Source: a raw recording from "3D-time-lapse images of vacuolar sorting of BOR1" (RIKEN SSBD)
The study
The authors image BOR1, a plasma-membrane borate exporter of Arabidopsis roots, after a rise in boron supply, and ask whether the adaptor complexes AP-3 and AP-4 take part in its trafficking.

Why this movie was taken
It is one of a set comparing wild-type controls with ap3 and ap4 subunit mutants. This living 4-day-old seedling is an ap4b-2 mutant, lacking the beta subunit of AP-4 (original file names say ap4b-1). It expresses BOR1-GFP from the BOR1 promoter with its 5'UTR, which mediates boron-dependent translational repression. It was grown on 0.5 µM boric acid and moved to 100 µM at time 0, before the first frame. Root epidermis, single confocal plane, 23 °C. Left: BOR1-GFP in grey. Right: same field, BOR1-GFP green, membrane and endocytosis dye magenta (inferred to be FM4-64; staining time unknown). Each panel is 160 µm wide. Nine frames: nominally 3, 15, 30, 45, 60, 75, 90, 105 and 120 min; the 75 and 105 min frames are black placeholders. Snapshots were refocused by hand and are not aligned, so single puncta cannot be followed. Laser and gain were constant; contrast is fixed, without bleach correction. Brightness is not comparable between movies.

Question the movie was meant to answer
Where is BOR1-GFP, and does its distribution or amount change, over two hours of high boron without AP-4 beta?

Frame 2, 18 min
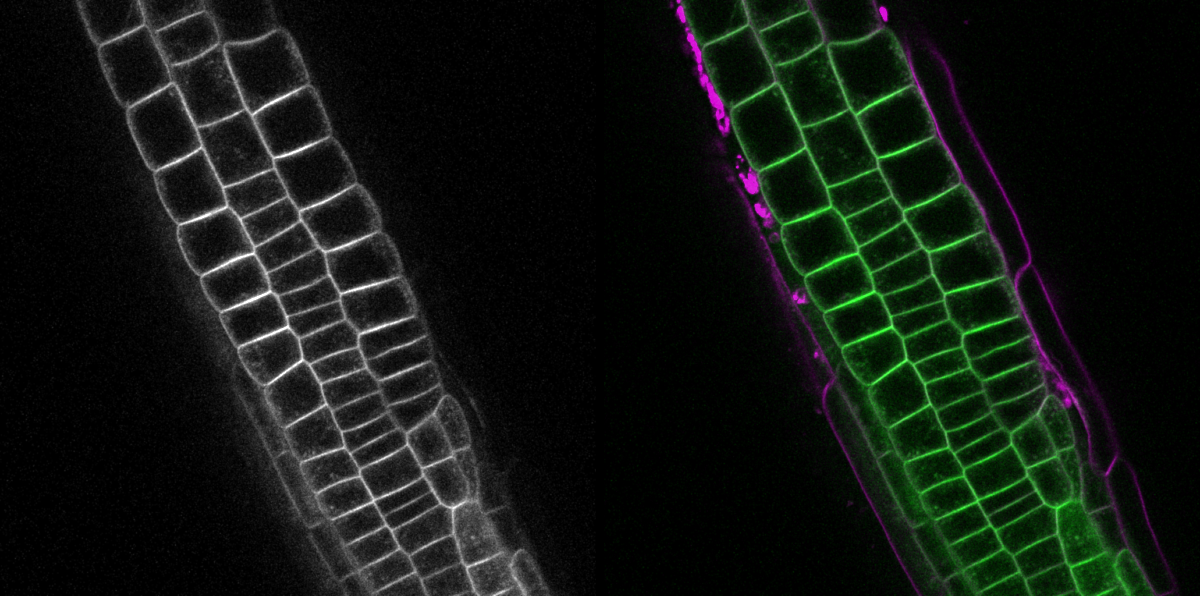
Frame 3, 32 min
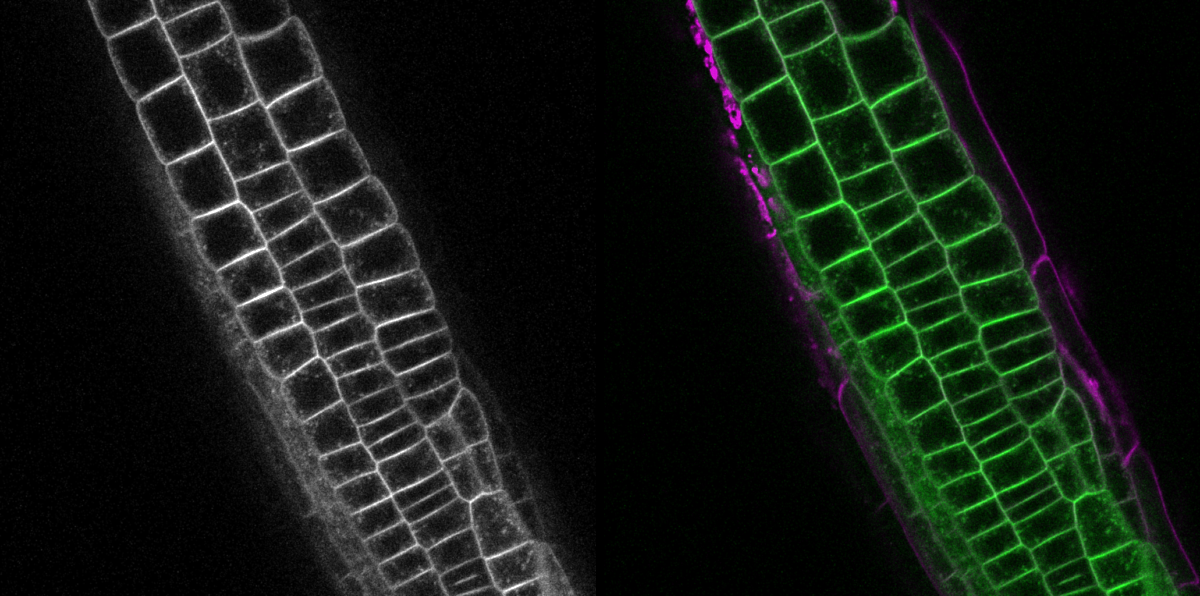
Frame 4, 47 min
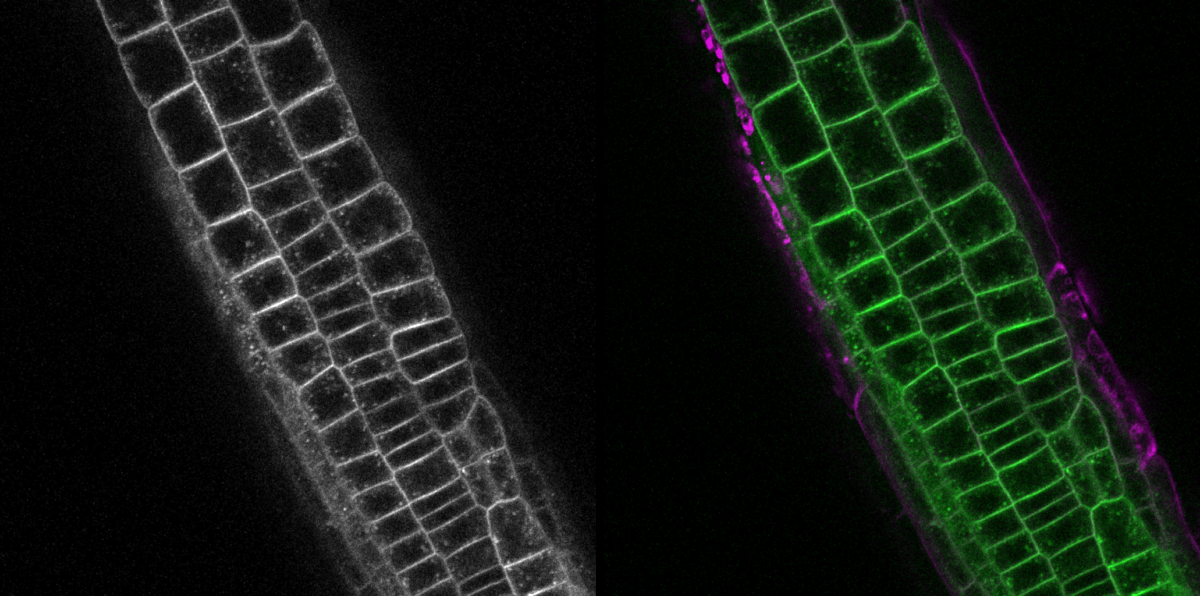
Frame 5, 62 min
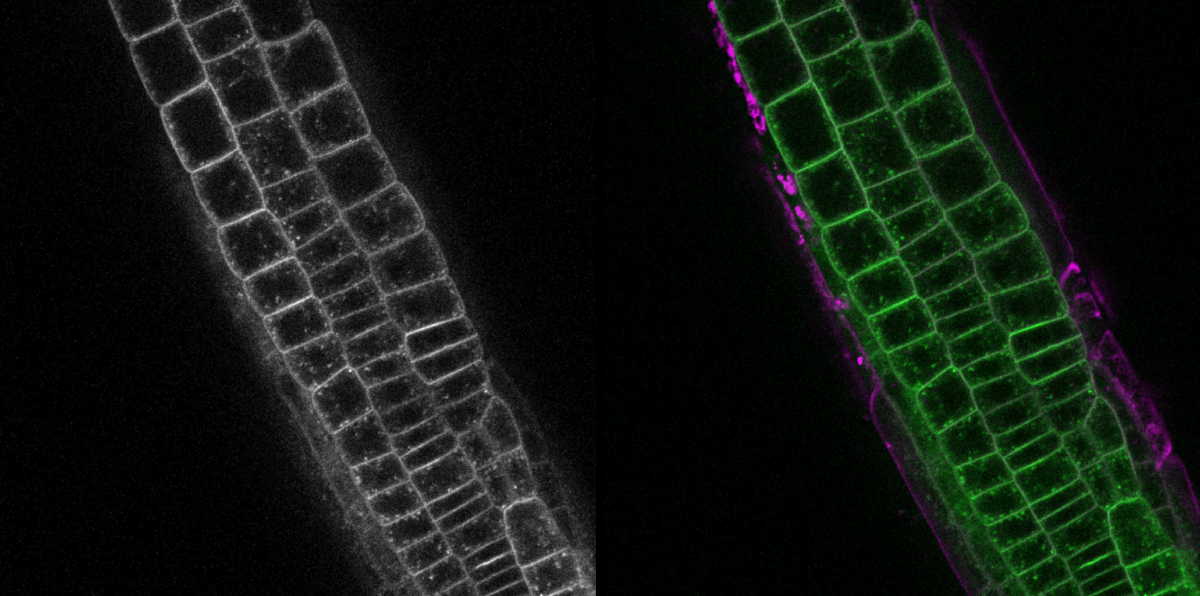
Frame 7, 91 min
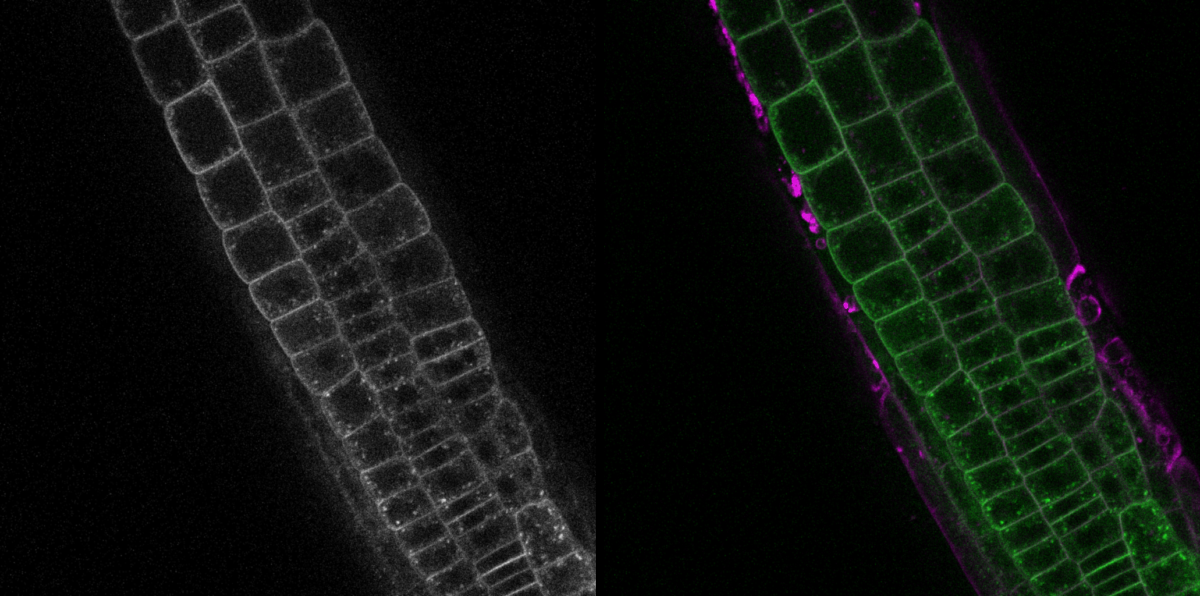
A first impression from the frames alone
Daughters of a recent division keep BOR1 on their whole outline long after their neighbours have lost it. Seen: at 47 and 62 min the two daughters are outlined more strongly than neighbours in the same file. The older outer and end walls stay bright as well as the new plate. By 91 min they have lost about half their signal and hold small puncta. New-plate delivery explains the plate but not the older walls. Inference: a cell that has just left mitosis may internalise BOR1 later than its neighbours, through reduced endocytosis, delayed ubiquitination, or secretion that outpaces removal. If so, part of the cell-to-cell spread in the boron response would follow the cell cycle. Only one daughter pair shows it, and local focus could contribute.

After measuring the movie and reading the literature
Some newly divided cells shed BOR1 late
In two roots lacking AP-4, five of six newly divided cell pairs had at least one older wall that kept the boron exporter BOR1 longer than the measured walls of cells in the same file not seen to divide, but only one pair did so on both older end walls and no dividing normal cell could be tested.

The decisive tests could not be run. No dividing wild-type cell could be followed, and there is no neutral membrane marker, mitotic marker or z-stack. What follows is a count in two AP-4 mutant roots, with pairs and time windows chosen after viewing.

BOR1 exports borate and is withdrawn from the plasma membrane when boron is plentiful. In the main movie one epidermal cell is finishing cytokinesis at 3 min and its daughters later look brightly outlined. Their upper old wall began level with the next two end walls up the file, held 68% at 62 min when those held 32-35%, and converged with them by 120 min. Between 62 and 91 min it fell as fast as its neighbour, so it looks delayed by about 20 min. That lag rests on one wall. The lower old wall and inner lateral wall are not clearly different from the cell below, so 'whole outline' is not established. 'Long after' is too strong: undivided cells in the left file keep as much.

Six pairs could be measured. At least one old wall exceeded every measured same-file control in five of six, but both did in only one, and six of twelve walls did overall. The best case is an ap4m-3 pair with a half-built plate at 32 min: its old walls keep 89-99% at 91 min, against 40-51%. Two ap4m-3 walls with no division seen keep 60-68%, matching the weaker daughter wall there. One pair is essentially negative. Two wild-type bright cells are not strong retainers.

Single planes could mislead through tilt or focus; each time point is one refocused slice. Sharp steps between adjacent cells over several frames argue against it but do not exclude it. There is no projection. Smoothing, near-saturation at 3 min and hand-placed walls add error, and end walls are shared with neighbours. Bleaching and fixed contrast act on the whole frame.

Seen: some old walls of recent daughters lose BOR1 later. Untested: cause. Plates brighten or hold while the rest fades, and cargo is known to be sent to the division plane, so extra delivery is as open as a lag in endocytosis or ubiquitination. In two pairs the plate is much brighter than the old walls and could feed them.

The source paper was not found and the record is silent. The nearest opened paper uses the same assay without mentioning division. What would be new is the link to time since division.

Next test: align loss curves to plate completion in wild type, blinded, with a neutral membrane marker and the K590 mutant.

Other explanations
1. Extra delivery after cytokinesis (secretion or recycling, or spread from the plate). About 30% as main cause; it may act with a lag. For: plates brighten or hold while the rest fades; cargo is redirected to the division plane in cytokinesis (PMC3979144); the plate is brighter than the old walls in the ap4m-3 left pair from 32 min (0.87 against 0.69) and the main middle pair (0.57 against 0.28), so it could feed them. Against: old walls hardly gain signal, and in the main pair C is brighter than the plate through 62 min.
2. Ordinary cell-to-cell or file-to-file variation, with selection by eye. About 30%. For: left-file walls retain as much as C; two ap4m-3 middle-file walls with no division seen keep 0.68 and 0.60; undivided bright cells exist. Against: two wild-type bright-outlined cells lose signal almost like their neighbours (0.31-0.35 against 0.24-0.31 at 62 min).
3. Focus or tilt: about 10%. Against: sharp steps between adjacent cells over several refocused frames. For: single planes, and a left-right gradient in the root.
4. Bleaching or display scaling: under 3%; both act on the whole frame. Near-saturation at 3 min affects C and B alike.
5. AP-4-specific effect: cannot tell; all six pairs are in AP-4 mutants.
(These overlap and do not sum to one.)

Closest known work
Nearest opened: PMC8136889 (passages). Same assay: BOR1-GFP loss from root epidermal plasma membrane after 100 µM boron, K590 ubiquitination needed, quantified per cell. The words dividing, cytokinesis, cell plate and mitosis do not occur. Left as new: the possible link between time since division and timing of loss.
PMC3979144 (passages): in Arabidopsis cytokinesis, endocytosed and new proteins go to the division plane. Explains the bright plate, not later loss from old walls. It also notes that polar recycling occurs throughout mitosis and cytokinesis, so recycling to old walls is a live alternative.
PMC3954168 (passages): BOR1-GFP in BY-2 cells, polar and degraded under high boron; no division timing in the passages returned.
PMC7997971 (passages): TGN zones and AP-4; no BOR1 division timing in the passages returned.
PMC3924242 (abstract only): mitotic shutdown of clathrin-mediated endocytosis in mammalian cells; similar idea, but animal cells and mitosis itself.

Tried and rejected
Optical-flow registration of all walls: merges and blurs thin walls and lowers C at 62 min from 0.68 to 0.57; kept as a conservative control, and it weakens the case. Lateral walls: faint or badly snapped where the file bends; values reported, not relied on. FM4-64 as neutral membrane marker: seen only at the surface, so the stated refutation could not be tested. Wild-type bright cells: measured, not strong retainers. Claim that both old walls of every pair are retained: rejected (1 of 6 pairs). Source paper search: not found.

